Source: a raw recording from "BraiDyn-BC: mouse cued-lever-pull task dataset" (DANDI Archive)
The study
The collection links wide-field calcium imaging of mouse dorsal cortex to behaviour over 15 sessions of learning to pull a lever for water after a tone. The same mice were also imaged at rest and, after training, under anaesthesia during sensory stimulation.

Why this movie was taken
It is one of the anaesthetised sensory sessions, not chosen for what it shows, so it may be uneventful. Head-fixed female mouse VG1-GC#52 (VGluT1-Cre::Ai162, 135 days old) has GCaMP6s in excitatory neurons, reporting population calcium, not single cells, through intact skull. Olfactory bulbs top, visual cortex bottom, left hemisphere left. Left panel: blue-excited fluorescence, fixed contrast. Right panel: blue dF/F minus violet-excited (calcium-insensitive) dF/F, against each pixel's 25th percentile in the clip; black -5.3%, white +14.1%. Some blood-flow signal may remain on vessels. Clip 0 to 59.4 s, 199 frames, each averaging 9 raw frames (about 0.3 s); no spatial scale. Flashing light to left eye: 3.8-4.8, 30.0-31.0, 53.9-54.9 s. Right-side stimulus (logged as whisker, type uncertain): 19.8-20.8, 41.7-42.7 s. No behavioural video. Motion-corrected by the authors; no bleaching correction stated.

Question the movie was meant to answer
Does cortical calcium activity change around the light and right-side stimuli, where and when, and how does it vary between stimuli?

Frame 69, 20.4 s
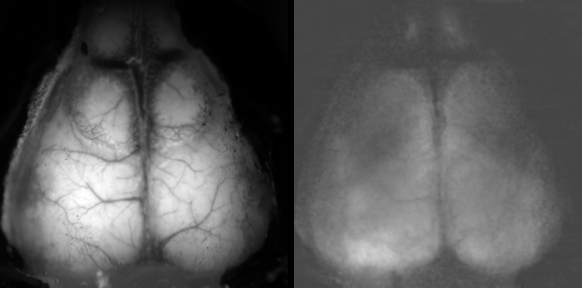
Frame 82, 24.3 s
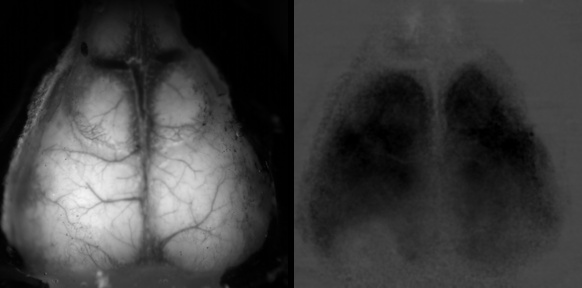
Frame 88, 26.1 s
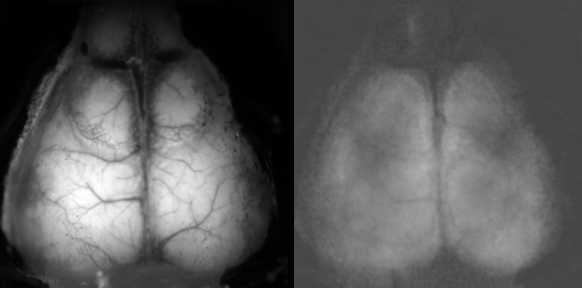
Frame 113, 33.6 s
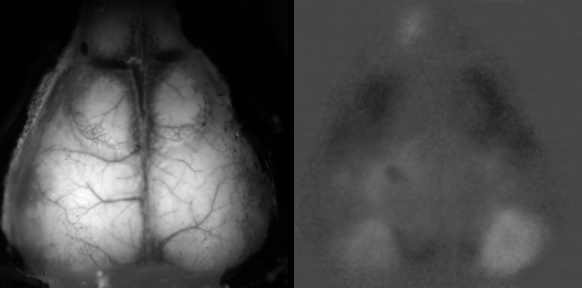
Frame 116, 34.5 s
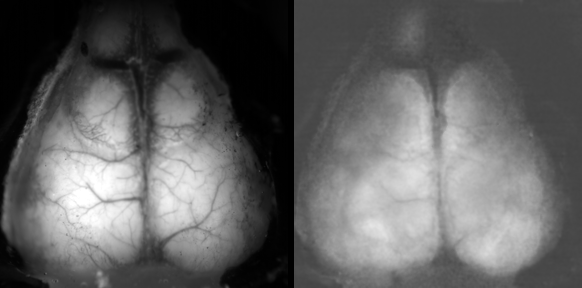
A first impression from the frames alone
The visual area that led after a stimulus usually leads the next burst 2-3 s later, as if side bias survives the intervening lull. Seen: left visual cortex leads after the 19.8 s stimulus and again at 22.8 s. The right leads at 30.6 s and again, much more strongly, at 32.1-32.7 s. The left leads at 42.3-42.6 s, and the next wave starts in left posterior cortex at 44.1-44.4 s. The right is slightly ahead at 54.3 s and at 56.1 s. The first flash is the exception: a brief right lead was followed by a left-led burst at 5.1-5.7 s. Inference: input may leave one visual area more excitable, so that it re-ignites first when the network next recovers (short-term facilitation, lingering local firing or thalamocortical rebound). The notes discuss the delay of these bursts but do not treat their side as carry-over. Four of five trials is suggestive only. The patch was never fully silent in some trials, and slow GCaMP6s decay could carry some bias forward.

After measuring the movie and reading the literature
Late visual burst favours the side just stimulated
In one anaesthetised mouse, and less surely in a second, the visual cortex opposite the stimulated side stays somewhat more active for two to three seconds; this looks like a late part of the same response plus ordinary slow fading, and there is no sign that the next burst starts first on the remembered side.

Two tests count against the proposed carry-over. Spontaneous waves with a comparable, though smaller, early imbalance keep their side in 8 of 8 cases when a 1 s indicator decay is removed, and in 5 of 8 with 1.5 s. And no second burst starts measurably earlier on the favoured side (0 of 4; lags within 0.1 s, frames 0.3 s).

What is seen is a persistent brightness difference. In 4 of 5 trials the same visual area is brighter at the first peak, in the lull and at the second peak; the first flash flips. The patch is not reset in the lull, so 're-ignites' is the wrong word. Since 21 of 26 spontaneous wave pairs also share sign, four of five means little alone. Raw rises from lull to second peak are about equal on both sides; after deconvolution the contralateral one is 7-24% larger at a 1 s decay in 4 of 4. The second burst is mainly two-sided with a small same-side excess.

Over 11 visual-type events in three mice, early activity favours the contralateral side in 11 of 11 and late activity (1.2-3.0 s) in 9 of 11; 8 of 11 show two humps separated by a gap. The pooled late excess beats circular shifts (p 0.007 or lower at both decay constants) and is absent in a somatosensory control. It is firm in mouse #52, borderline in #53 (p 0.046, then 0.091) and not repeated in #85 (p 0.34). In the unclipped left panel it falls to 7 of 11 at 1.5 s.

I favour, at about even odds, one stimulus evoking an early and a late contralateral-biased response, with the slow wave and slow decay on top. The gap and regrowth argue for this; the matched spontaneous waves and sensitivity to decay constant argue for plain slow fading, which I put at 35%. Genuine carry-over gets about 10%: once side is fixed, early size barely predicts late size. The mechanism is untested, and onset and offset cannot be separated.

Averaging to 0.3 s could hide short leads, and clipping affects deep troughs, but the raw panel shows the same difference (r 0.97), so display and correction did not create it.

The source paper reports contralateral occipital responses averaged over 2 s; no late component appears in the passages I read. The nearest opened paper reports early and late V1 responses (0.4-2 s) to brief flashes in awake mice; a long second component is known under deep isoflurane. Only the left-right comparison in one or two mice is left as new.

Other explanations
1. Generic slow fading of any asymmetry, from GCaMP6s decay plus ordinary persistence (about 35%). For: matched spontaneous 8 of 8 at tau 1; late excess falls with tau, p 0.004-0.007 at 1.5; at tau 1.8 several events are at or below zero; left panel only 7 of 11 at tau 1.5; the 41.7 and 53.9 s second-rise differences nearly vanish at 1.5. True tau is not known: the fastest apparent decay is 1.0-1.2 s, median 1.6-1.7 s. Against: gap then second hump in 8 of 11; D re-grows 2.8 to 4.2 at 31.2-32.1 s, which passive decay cannot do.
2. True carry-over: excitability bias makes that side re-ignite (about 10%). For: D at first and second peak r = 0.84 over 12 events against 0.21 over 26 unmatched spontaneous pairs; deconvolved second rise larger contralaterally in 4 of 4. Against: r = 0.84 is confounded by stimulus side; simultaneous rises; weak within-side correlation; #85 negative.
3. Artefact or chance (about 5%). Display clipping, haemodynamic subtraction and the percentile baseline do not create it: the unclipped, uncorrected left panel gives the same D (r 0.97), and opposite stimuli give opposite signs, excluding a fixed gain difference. A residual blood-flow contribution to the late part is not excluded.

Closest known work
NEAREST OPENED: PMC4537103 (Funayama 2015). Same: biphasic V1 response to contralateral flash, with an early part, a dip, and a late slow part at 0.4-2 s, also in voltage-dye imaging. Differs: awake mice, 17-50 ms grating flashes, late part not evident for flashes over 200 ms, one hemisphere, no left-right comparison.
PMC3504086 (Land 2012; opened). Same: under deep isoflurane a short-latency V1 response is continued by a long-lasting second component, not coupled to stimulus offset and resembling spontaneous bursts. Differs: latency about 130 ms, recordings in right visual cortex only.
PMC9722264 (2022; opened). Same: stimuli trigger waves in slow-wave state, with refractoriness. Differs: no side persistence in passages read.
PMC5174115 (review; opened): sensory-like patterns in slow waves; cites Han 2008.
PMC3576032 (Han 2008, reverberation of recent visual experience in spontaneous waves): could not be opened; by title the closest to carry-over.
LEFT AS NEW: only the left-right difference over about 3 s after a 1 s stimulus under this anaesthetic, in 1-2 mice.

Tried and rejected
Earlier start on the favoured side: not seen, 0 of 4, with 0.3 s frames limiting the test. My first argument from equal raw rises was incomplete, since the higher side also decays more; deconvolved rises favour the contralateral side in 4 of 4. Random-onset null (p near 0) used overlapping windows; replaced by circular shifts. Automatic peaks missed the first peak for rec_16130952 3.8 s; fixed windows used instead. Unmatched spontaneous pairs (r 0.21) were a poor control; the better-matched one (8 events, smaller asymmetry) went against a stimulus-specific effect at tau 1. Small late positives also follow non-visual stimuli in #85: 3 of 4, up to 0.93. ROI size: wide and core agree.
Data handling: 9-frame averaging (0.3 s) hides short leads and smears components. ROIs came from a map that includes the same light trials, which can inflate size but not force a late sign. Up to 72% of left-ROI pixels clip black and 15% white in single right-panel frames. The 60 s excerpt gives 5 trials and cuts one flash in #53.
Not possible here: onset/offset separation, electrical recording, full sessions.

